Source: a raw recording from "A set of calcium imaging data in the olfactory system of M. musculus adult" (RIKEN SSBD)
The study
The authors use in vivo two-photon GCaMP imaging at several levels of the adult mouse olfactory system (sensory neuron cell bodies, their axon terminals in the olfactory bulb, and mitral/tufted cells) to compare activity during nasal airflow and during odors.

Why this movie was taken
It is one of a series of repeated trials at different airflow rates (files at 50, 100, 200 and 300 are listed, probably mL/min). This is field anterior1, rate 200, trial 4: olfactory sensory neuron axon terminals in glomeruli of a living mouse. The GCaMP variant is not recorded. Both panels show the same 509 x 509 µm field. Left, gray: fluorescence. Right: dF/F against the mean of 0-9 s; black no change, red +12%, yellow +32%, white +60% or more, blue -10%, cyan -20%. There are 104 frames, 0.429 s apart, as a 3-frame running mean, from 0.0 to 44.2 s. Airflow times are not recorded; onset at about 13 s is inferred from sampled trials of the series, and the end is unknown. There is no breathing trace and no motion or bleaching correction. The scan is too slow to resolve sniffs, and fast flicker or banding may be aliasing.

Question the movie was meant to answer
Does nasal airflow at this rate change calcium in the sensory neuron terminals, and if so, where and when?

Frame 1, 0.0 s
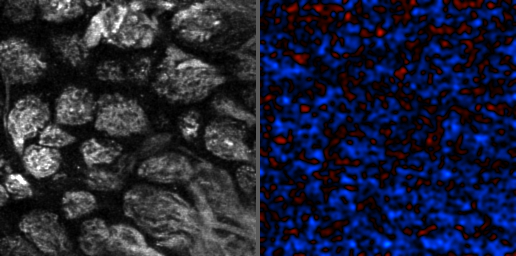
The axon terminals of olfactory sensory neurons fill this patch of the olfactory bulb, gathered into glomeruli that appear as rounded, textured islands of GCaMP fluorescence. In mouse, axons from neurons expressing the same odorant receptor converge on the same few glomeruli, so each island is probably one receptor channel. The streaming fibres among the lower glomeruli are probably olfactory nerve axons on their way in. The dark gaps probably hold unlabelled juxtaglomerular cells, glia and vessels.

When spikes arrive, voltage-gated channels admit calcium, which triggers glutamate release onto mitral, tufted and periglomerular dendrites. GCaMP reports that presynaptic calcium, which local GABA and dopamine can also reduce. Other work shows that many sensory neurons respond to mechanical force through the cAMP pathway also used for odors, so airflow alone might excite some channels, though traces of odorant in the air could do the same.

The terminals are now at rest, before the inferred airflow. Brightness differs between glomeruli, but this mixes GCaMP level, axon density and focus with resting calcium, so it does not rank activity. The dF/F map is a fine mottle that ignores glomerular borders, and its slight bias below baseline is shared across the field, so no glomerulus stands out as active.

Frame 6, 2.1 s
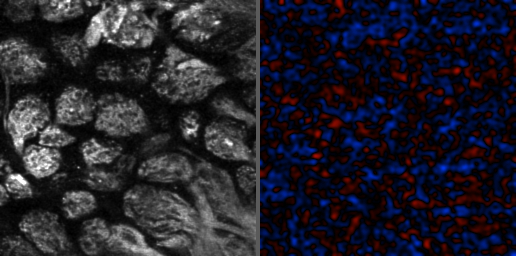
The sensory neuron terminals stay at rest, with no glomerulus raising its presynaptic calcium. The dF/F mottle sits slightly below baseline for most of the interval, by about 3% in the brightest glomeruli and under 1% in the dark gaps, and returns close to zero by 2.1 s. Calcium entry driven by one receptor channel should fill that glomerulus and stop at its border, but here all labelled tissue shifts together, fibre bundles included, and the weak positive patches at the end tend to form horizontal streaks. A slight change in focus or blood volume, or scan-line banding, is therefore the likelier cause. A weak input shared by many glomeruli cannot be excluded, because unlabelled gaps would barely show any of these changes.

This quiet does not mean the axons are silent. In other work, sensory neurons fire spontaneously and many follow breathing. Each frame here averages about 1.3 s, probably several breaths, so breath-locked calcium would blur into a steady level. What the frames support is a stable mean calcium, the reference for judging any response to airflow.

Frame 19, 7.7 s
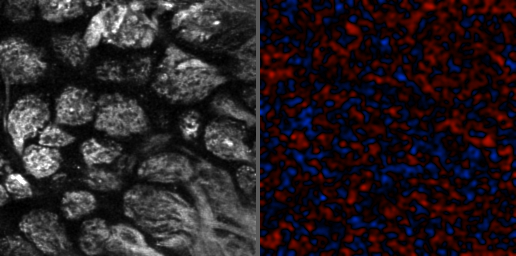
The sensory neuron terminals remain at rest, and no receptor channel raises its presynaptic calcium on its own. A faint positive bias spreads through the field after about 3 s, is broadest near 5 s, and has partly faded into mixed mottle by 7.7 s. It is shared by glomeruli and fibre bundles, reaching about 2% in the brightest tissue and only a trace in the gaps, and its strongest patches are horizontal bands that move between frames.

Because the scan samples each row at a different moment, any rhythm shared by the tissue would appear as such bands. Brain pulsation or slight shifts in focus could do this, but so could breathing-locked calcium common to many sensory neurons, and without a breathing trace these cannot be separated.

The rise from slightly negative to slightly positive values is opposite to what steady bleaching would produce. It also sets a caution for the airflow period: a weak, field-wide change of this size would not be convincing, whereas a sustained rise confined to particular glomeruli would be.

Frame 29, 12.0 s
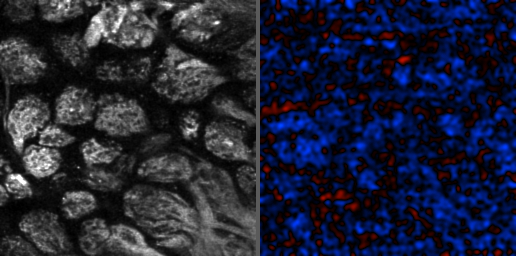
The sensory neuron terminals receive no detectable extra drive, and no glomerulus raises its calcium before the inferred airflow onset. Instead, fluorescence sags below baseline across the field, starting as mixed mottle near 9 s, leaning negative by about 10 to 11 s and reaching about -3% in the brightest tissue by 12.0 s. The sag deepens with the brightness of the tissue and is not picked out by any receptor channel, and the few positive remnants are thin horizontal streaks.

A true calcium fall is possible if breathing-driven firing slackened or local GABA suppressed entry. But a focus drift, or a change in blood volume, which absorbs light, would also dim labelled tissue most, since dark gaps have little signal to lose. The earlier rise followed by this fall does not fit steady bleaching alone. Glomerular structure stays intact, so any drift is small. An airflow response would now start from slightly below zero, making weak rises easy to underestimate.

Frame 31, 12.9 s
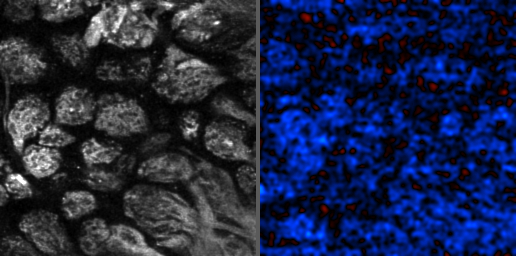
The sensory neuron terminals still show no calcium rise in any glomerulus as the inferred airflow onset arrives. Instead, the fall below baseline deepens between 12.4 and 12.9 s to about -5% in the brightest tissue, and most of the scattered positive streaks disappear. Because of the running mean, this frame may already include the first moments of flow, so the dip cannot be placed firmly before or after onset.

The fall partly follows anatomy: it is clearest over the cluster of glomeruli on the left and over the small isolated glomerulus on the right, at about -6 to -7%. This does not by itself show a drop in terminal calcium, because a focus or blood-volume change would also dim labelled tissue more than dark gaps. The incoming fibre bundles dim too. Presynaptic inhibition by GABA or dopamine should act mainly at terminals, so a fall in the axon bundles would fit reduced firing better, perhaps from a change in breathing. Other trials of this field show no such dip at this moment, so it is probably not part of the airflow response.

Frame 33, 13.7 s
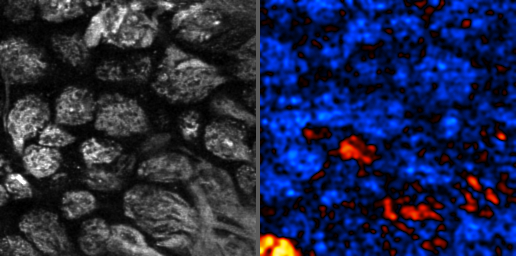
Calcium now enters the sensory neuron terminals of a few glomeruli, the first channel-specific response of this trial, and its timing fits the inferred airflow onset. The glomerulus at the lower left corner is already up by about 9% at 13.3 s and reaches about +25%, with a core above +40%, by 13.7 s. By then a small central glomerulus has risen by about 5% on average and up to 20% at its core, within its own borders, while most neighbours stay slightly below baseline. Focus drift or blood volume would not pick out single glomeruli this way, so spikes arriving in particular receptor channels are the likelier cause.

The large striated glomerulus and nearby incoming fibres rise only in patches, by up to about 20%, perhaps because some axons are recruited first. The corner's lead may not be a true order: the running mean blurs onsets, stronger responses emerge sooner, and rows are scanned at different moments. Mechanical excitation, trace odorants or altered sniffing could each drive this selective pattern.

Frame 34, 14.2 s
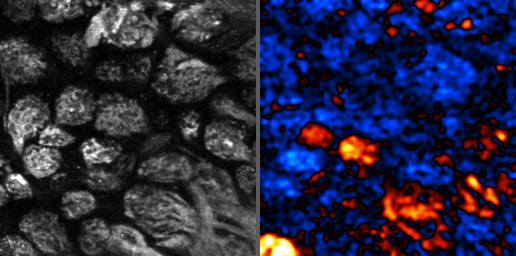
Calcium keeps building in the responding sensory neuron terminals, and more receptor channels join. A small glomerulus in the left cluster, only patchy along its upper edge at 13.7 s, now fills to its border at roughly +7-16%. The small central glomerulus climbs to about +16%, above +40% at its brightest point, and the corner glomerulus passes the +60% limit across about a quarter of its active area. Patches also appear at the top margin, in a large glomerulus near the right side and in a small one at the right edge. Some of this steady climb comes from the running mean, but continued spiking and slow GCaMP kinetics probably add to it.

In the large striated glomerulus and the incoming fibres, the same patches strengthen in place and spread, without matching negative edges or a measurable sideways shift. This favours recruited axons over movement.

The glomerulus just below the left-cluster responder slips from about -9 to -11% while its other neighbours begin to recover from the earlier sag. Lateral presynaptic inhibition or reduced firing could contribute, but the change is still small. Such contrast between neighbours argues against a uniform drive.

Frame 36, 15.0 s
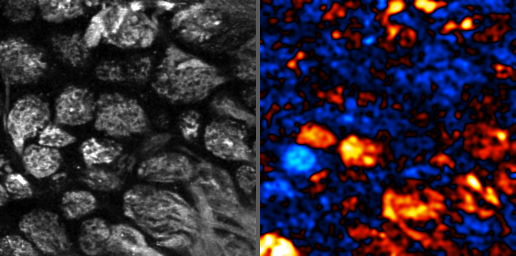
Calcium is now moving in opposite directions in neighbouring receptor channels. In the small glomerulus of the left cluster, the sensory neuron terminals rise to about +20-25%, while those of the glomerulus just below fall from about -11% to -15%, deeper at the core. That fall fits the glomerulus's outline and deepens as the surrounding dimming fades, so a persisting sag does not explain it.

A real drop requires resting calcium to lose, probably from spontaneous or breathing-driven firing; isolated sensory neurons fire at up to about 10 Hz [PMC13116878]. Reduced firing of that channel, for example if a trace odorant blocked its receptor, and presynaptic inhibition by GABA or dopamine both fit. GABA-B inhibition appears to act largely within a glomerulus [PMC7335155], so suppression from the active neighbour is less certain.

More channels reach their peak. The corner and central glomeruli top out near 14.6 s, the central one at about +25% with a core near +55-60%. Bright patches at the top margin reach about +25%, a rise as lasting in onset as the others, and a large glomerulus near the right side fills to its border at roughly +6-12%. The small right-edge glomerulus also climbs by about 7%. The early peaks suggest that drive or receptor-neuron responsiveness is already levelling off.

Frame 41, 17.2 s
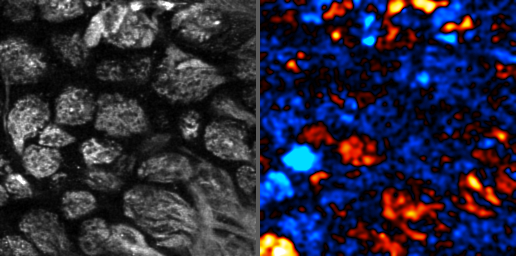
The sensory neuron terminals that gained calcium are now losing it, while suppression deepens in others. The left-cluster responder falls steadily from about +20% to +6%, and the central glomerulus from about +23% to +9%. The corner glomerulus loses about a quarter of its peak but stays near +35% or more over most of its area. Receptor-neuron adaptation, presynaptic GABA-B inhibition or weakening flow could each explain this decline.

The glomerulus below the left-cluster responder passes the -20% limit across most of its outline by about 17 s while keeping its internal texture, and the small bright glomerulus beside it at the left edge drops to about -13%, near -19% in its core. Suppression growing as the active neighbour fades weakens the case for inhibition driven by that neighbour. Firing that stays reduced, with calcium and slow GCaMP still settling, fits better.

The patches in the incoming fibres also decline, by roughly 30-40%, while the top-margin patches hold near +28%. Small negative patches now grow inside the top glomeruli on the same schedule as the left suppression. No sideways shift accompanies them, so suppressed axons are a better explanation than displacement, although a local focus change remains possible.

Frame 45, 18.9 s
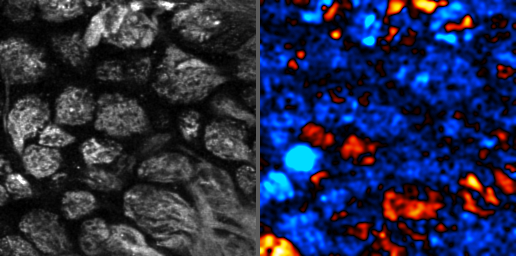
The responding sensory neuron terminals settle to different fractions of their peaks. The corner glomerulus falls to mostly about +28%, half of its peak fluorescence change. The central one and the left-cluster responder sit near +6-7%, about a third of theirs. The large glomerulus near the right side that joined at 14.2 s is back slightly below baseline. The upper striated glomerulus holds near +7-9%, about half of its own peak, while the brightest fibre patch and the top-margin patches keep roughly three quarters. Weakening flow alone does not easily give such different fractions; channel-specific adaptation fits better. The small right-edge glomerulus does not fade at all.

The two suppressed glomeruli on the left fall further, one still past -20% and its neighbour near -17%, and a larger glomerulus below them reaches about -9%. The negative patches in the top glomeruli spread alongside. None rebounds as the responders fade, which again favours sustained loss of background firing.

The large tapered glomerulus and the round one near the centre drift to roughly -6%, faintly tracing their outlines. Spontaneous firing may be falling there too, but bleaching or focus drift would also show most clearly in labelled tissue.

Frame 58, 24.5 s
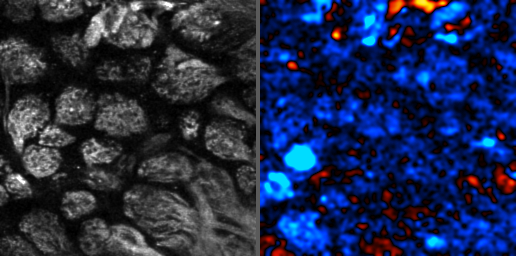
Calcium drains from the responding sensory neuron terminals almost together, as if their shared drive has stopped. The central glomerulus, left-cluster responder and upper striated glomerulus hold roughly steady to about 21.5-22 s. The first two ease slightly sooner, and then all fall steeply from about 23 s. All three are near baseline by 24.5 s, and the corner glomerulus is within a few percent of it. This common ending suggests that airflow stopped around 22-23 s, although no record confirms it; responders in other 200 and 300 trials of this field fall at the same moment. Channel-specific adaptation probably explains the earlier partial decline, but not this synchronized one. Averaging and GCaMP decay stretch the fall.

Most patches in the incoming fibres collapse too. The top-margin patches lag, still near +19%, and the small right-edge glomerulus is slower as well, so some axons lose calcium later than others.

The glomerulus below the left-cluster responder bottoms out near -26% from about 19 to 23 s, beyond the map's floor, and has only begun to lift by 24.5 s. Its left-edge neighbour stays near -16%, and a larger glomerulus below them reaches about -11%. The negative patches in the top glomeruli stay deep. Firing or presynaptic inhibition in these terminals therefore recovers more slowly than excitation ends.

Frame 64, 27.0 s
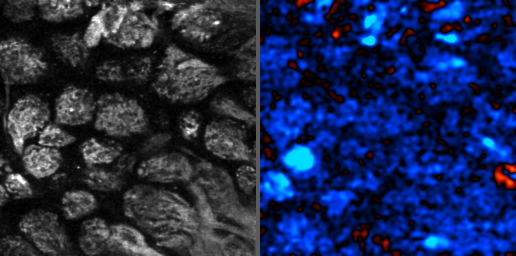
Most airflow-linked excitation has ended: the corner glomerulus, the strongest responder, reaches baseline by about 25 s. Residual patches in the incoming fibres shrink to a few traces. The top-margin patches drain more slowly, from about +19% to +2%, which GCaMP decay alone does not explain because other terminals cleared within about 2 s.

The suppressed terminals recover too, but slowly and unevenly. The one below the former left-cluster responder stays past the map's -20% limit at its core, yet its whole-glomerulus level lifts from about -24 to -19%. Its left-edge neighbour stays near -15%, and the larger glomerulus below lifts from about -11% to -8%. Because the wider field does not brighten with them, shared drift does not explain this. Returning background firing or waning presynaptic inhibition could. The negative patches in the top glomeruli persist on the same schedule.

The small glomerulus at the right edge weakens, then holds uneven patches of about +12-20%. It has been raised since about 14.2 s, so this is probably the slow tail of its airflow response: in other trials at 100 to 300 it also rises at onset and fades over many seconds.

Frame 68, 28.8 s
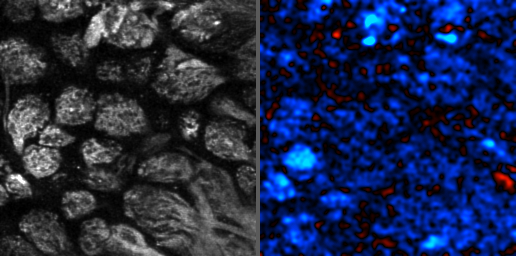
The most strongly suppressed sensory neuron terminals, in the glomerulus below the former left-cluster responder, continue to regain calcium. Its core, still past -20% at 27.0 s, lifts above that limit, and the glomerulus as a whole sits near -15% by 28.8 s, while its left-edge neighbour eases to about -12%. Measured against quiet glomeruli, roughly half of the deficit has now gone, about 6 s after the inferred end of airflow. The surrounding field also moves a little toward baseline, so a small part of the lift is shared drift.

The recovery started about when excitation ended, but excitation cleared within about 2 s, so GCaMP kinetics alone do not explain the slow return. Spontaneous firing that returns gradually fits, perhaps as a suppressing odorant clears, and prolonged presynaptic inhibition is not excluded. Recovery at a similar pace in other 200 and 300 trials makes chance focus drift unlikely.

The right-edge glomerulus keeps weakening patches near +10%, a slow tail of its earlier rise. The negative patches in the top glomeruli are still present but have begun to shrink, in step with the left suppression.

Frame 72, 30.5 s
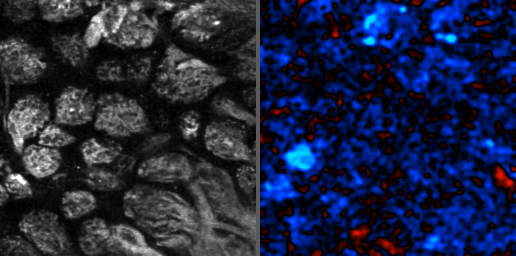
The most suppressed sensory neuron terminals pause in regaining calcium. The glomerulus below the former left-cluster responder stays near -15% throughout, even as much of the field moves toward baseline. Its left-edge neighbour eases to about -10%, and the larger glomerulus below fades to about -4%, though shared drift accounts for some of both. The negative patches in the top glomeruli shrink by about a third. Uneven recovery suggests that each channel regains its input at its own rate, perhaps as a suppressing odorant clears.

The right-edge glomerulus holds patches near +10%, long after the other responders cleared. Since its rise began with theirs, a slow decline of airflow-evoked firing or calcium fits better than an unrelated drive, although the patches are uneven and close to the image edge. Weak positive patches appear across two bottom-margin glomeruli only at 30.5 s, too briefly to separate calcium entry from row banding or movement.

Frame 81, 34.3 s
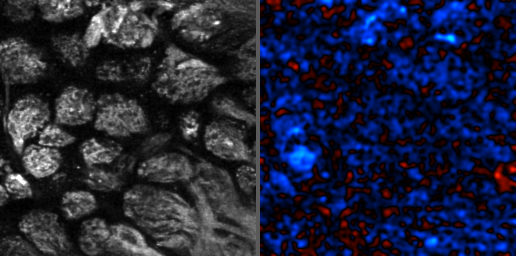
The suppressed sensory neuron terminals are again slowly regaining calcium. The glomerulus below the former left-cluster responder eases from about -15% to -11% by 34.3 s, still filling its outline, and its left-edge neighbour fades to a weak patch near -5%. This recovery, stretching more than 10 s past the inferred end of airflow, is far too slow for GCaMP decay. Background firing that returns gradually, perhaps as a suppressing odorant clears, fits better. The negative patches in the top glomeruli lose more than half of their extent over the same seconds, which supports a shared cause: axons there were probably suppressed too, though a local focus change that slowly reverses is not excluded.

The right-edge glomerulus shrinks to patches near 31.8-32.6 s, then brightens weakly again around a dark core. A wavering tail of its earlier response or intermittent spontaneous firing could do this, and movement at the image edge could contribute. The bottom-margin rises dissolve into mottle, giving no sustained new response.

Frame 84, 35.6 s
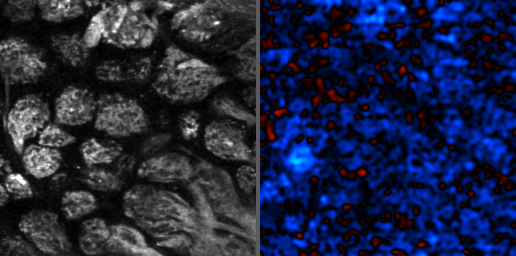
The sensory neuron terminals of the right-edge glomerulus lose their raised calcium, ending the last clear positive signal in the field. They still hold patches of about +8-11% at 34.8 s, shrink to a strip along one side at 35.2 s and reach baseline mottle by 35.6 s. The field dims slightly at the same time, but by only a percent or two, so shared drift explains just part of the fall. A pause in residual firing fits a drop within about a second, allowing for averaging and GCaMP decay; a small shift at the image edge could do the same.

The suppressed glomerulus below the former left-cluster responder stays near -12%, with no clear gain or loss, though the shared dimming may mask a small recovery. The large glomerulus near the right side, above the right-edge one, faintly dims to about -6%, too weakly to separate reduced firing from focus drift or bleaching.

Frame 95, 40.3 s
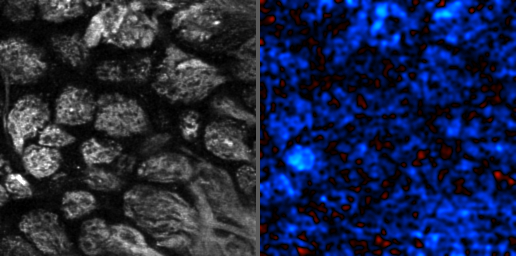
The sensory neuron terminals of the right-edge glomerulus regain a little calcium, so the loss at 35.6 s was a pause and not the end of that signal. The rise starts by 36.5 s, reaches +16-18% in a small patch at 37.3-37.8 s and shrinks to a thin trace by 40.3 s. Waxing and waning over seconds, with no other glomerulus joining, fits a fluctuating tail of its airflow response or intermittent spontaneous firing. However, the signal fills only the upper side and a diagonal strip, so tissue movement at the image edge remains a real alternative.

The suppressed glomerulus below the former left-cluster responder makes no further recovery, wavering between about -12 and -14% and filling its outline. The brightest tissue elsewhere also sits near -5%, so more than a third of this apparent deficit is shared drift or bleaching. The rest, about 8%, could be background firing that remains somewhat low 17 s after the inferred airflow end. The negative patches in the top glomeruli fluctuate at a small fraction of their former extent and are not a new event.

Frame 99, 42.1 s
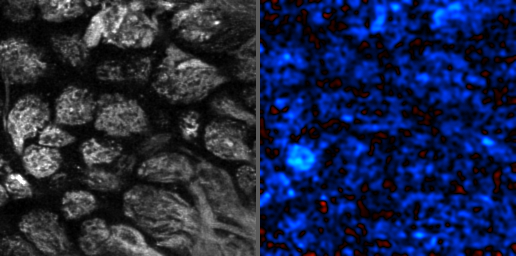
The sensory neuron terminals make no new coordinated response, and calcium in most receptor channels stays near or slightly below its pre-airflow level. In the glomerulus below the former left-cluster responder, the terminals look slightly deeper at about -14% by 42.1 s, still filling their outline. The field leans negative too, by about 3-5% in labelled tissue, so shared drift or bleaching accounts for part of the deficit but not all of it. About 19 s after the inferred end of airflow, this is too long for GCaMP decay. Background firing that remains a little low is possible, and so is a small lasting focus change.

The right-edge glomerulus keeps only faint positive traces, none above about 5% by 42.1 s, so its residual activity has nearly gone. The negative patches over the top glomeruli fluctuate weakly in the same places, perhaps from incomplete recovery of the same axons or from local drift.

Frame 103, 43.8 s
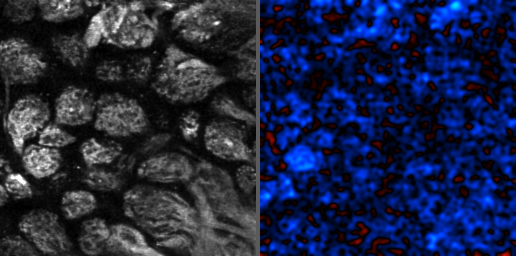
The sensory neuron terminals in the glomerulus below the former left-cluster responder regain a little calcium, easing from about -14% to -10% by 43.8 s while still filling their outline. The deepening at 42.1 s was therefore a fluctuation. Much of the field also moves slightly toward baseline, so part of this lift is probably shared drift. Bleaching cannot brighten terminals, but a local focus shift that partly reverses could, as could background firing that varies around a slightly reduced level. This one step does not establish full recovery.

The right-edge glomerulus loses its last positive patches, and no other channel becomes active. Only faint negative patches remain over the top glomeruli, so most of the change there has reversed.

Near the end of the trial, the selective excitation in the terminals has long cleared, and the main remnant is this one channel's modest deficit. That pattern supports a channel-specific, mostly reversible response to the inferred airflow, but cannot separate mechanical drive from trace odorants.

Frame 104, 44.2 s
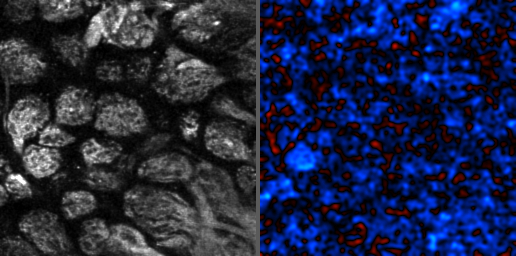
The sensory neuron terminals end the trial without any glomerulus regaining the calcium rise seen during the inferred airflow. The glomerulus below the former left-cluster responder stays near -11%, filling its outline, so its lift at 43.8 s goes no further. Its left-edge neighbour averages about -8%, only slightly below other labelled tissue, so it has largely recovered once the shared drift is allowed for. A small lasting loss of background firing in the deeper glomerulus would fit, but so would a local focus change. The small positive flecks that multiply elsewhere cross glomeruli and gaps alike, as noise or slight shared drift would.

Over the whole trial, several receptor channels gained calcium near 13-14 s and most lost it soon after 23 s, the right-edge one more slowly, while others fell and recovered over many seconds. This supports a selective, two-signed response rather than uniform drive. Without airflow or breathing records, the trial cannot tell mechanical force from trace odorants or altered sniffing.

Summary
Olfactory sensory neurons expressing the same receptor send axons to shared glomeruli, where spikes open calcium channels and trigger transmitter release; GCaMP reports that presynaptic calcium. From 0 to 12.9 s no glomerulus became active, and only weak, field-wide shifts occurred. From 13.3-13.7 s, calcium rose in the lower-left corner and small central glomeruli, then by 14.2-15.0 s in the left-cluster responder, patches of the striated glomerulus and incoming fibres, the top margin, and two glomeruli near the right edge. The corner's core passed +60%, and most others reached about +7-30%. The glomerulus below the left-cluster responder fell to about -15% by 15.0 s and bottomed near -26% at about 19-23 s, beyond the map's floor, joined more weakly by its left-edge neighbour, a larger glomerulus below, and patches in the top glomeruli. Excitation declined from its 14.6-15 s peaks, probably through adaptation, then mostly cleared together between about 23 and 25 s, suggesting that flow stopped. Suppression began to ease at that time but was only half gone by about 28.5 s. The deeper glomerulus was still near -11% at 44.2 s, of which about 3-5% was shared by the field.

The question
Largely yes, with limits. Sensory terminals changed calcium in particular glomeruli at the inferred airflow onset: the 12.9 s frame shows no rise, while 13.7-15.0 s shows rises that stop at glomerular borders beside neighbours that stay flat or fall. Frames from 22.7 to 25.5 s show the rises ending, and 16.7-24.5 s shows the suppression best. Five other trials of this field, at 50 to 300, show the main rises and the main fall in the same glomeruli at the same onset, so they belong to the stimulus and not to chance drift. At 50 and 100 the rises mostly faded before 20 s, and at 300 they were larger. "Where" is clear for whole glomeruli, less so for the uneven top and right-edge patches, where a local focus change remains possible although no sideways shift was found. "When" is blurred by averaging over about 1.3 s. Because flow times and breathing were unrecorded, the movie cannot separate mechanical force from trace odorants or altered sniffing.

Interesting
1. Neighbouring glomeruli lost calcium and recovered over more than 10 s, while excitation cleared in about 2 s. Background firing, which other work finds in these neurons [PMC13116878], may have been suppressed, perhaps by an odorant blocking the receptors; prolonged presynaptic inhibition is the alternative. I am confident of the drop, because it repeats across trials and the glomerulus keeps its texture, but unsure of the small remnant at the end. A calcium-insensitive red label, filtered air and a GABA-B blocker would test this.

2. By 18.9 s the central and left-cluster glomeruli had kept only about a third of their peaks, the corner and upper striated glomeruli about half, and the top-margin patches about four fifths. Receptor channels may adapt at different rates. I am moderately sure, since averaging and the shared sag affect these fractions. Longer flow steps with faster imaging and a breathing record could test it.

3. The small right-edge glomerulus rose with the others but faded over many seconds, with a pause at 35.6 s, and it does so slowly in other trials at 100 to 300. A lasting aftereffect of airflow in one channel is possible; my confidence is moderate to low because its uneven rim at the image edge could include movement. Recentring the field and applying motion correction would decide.

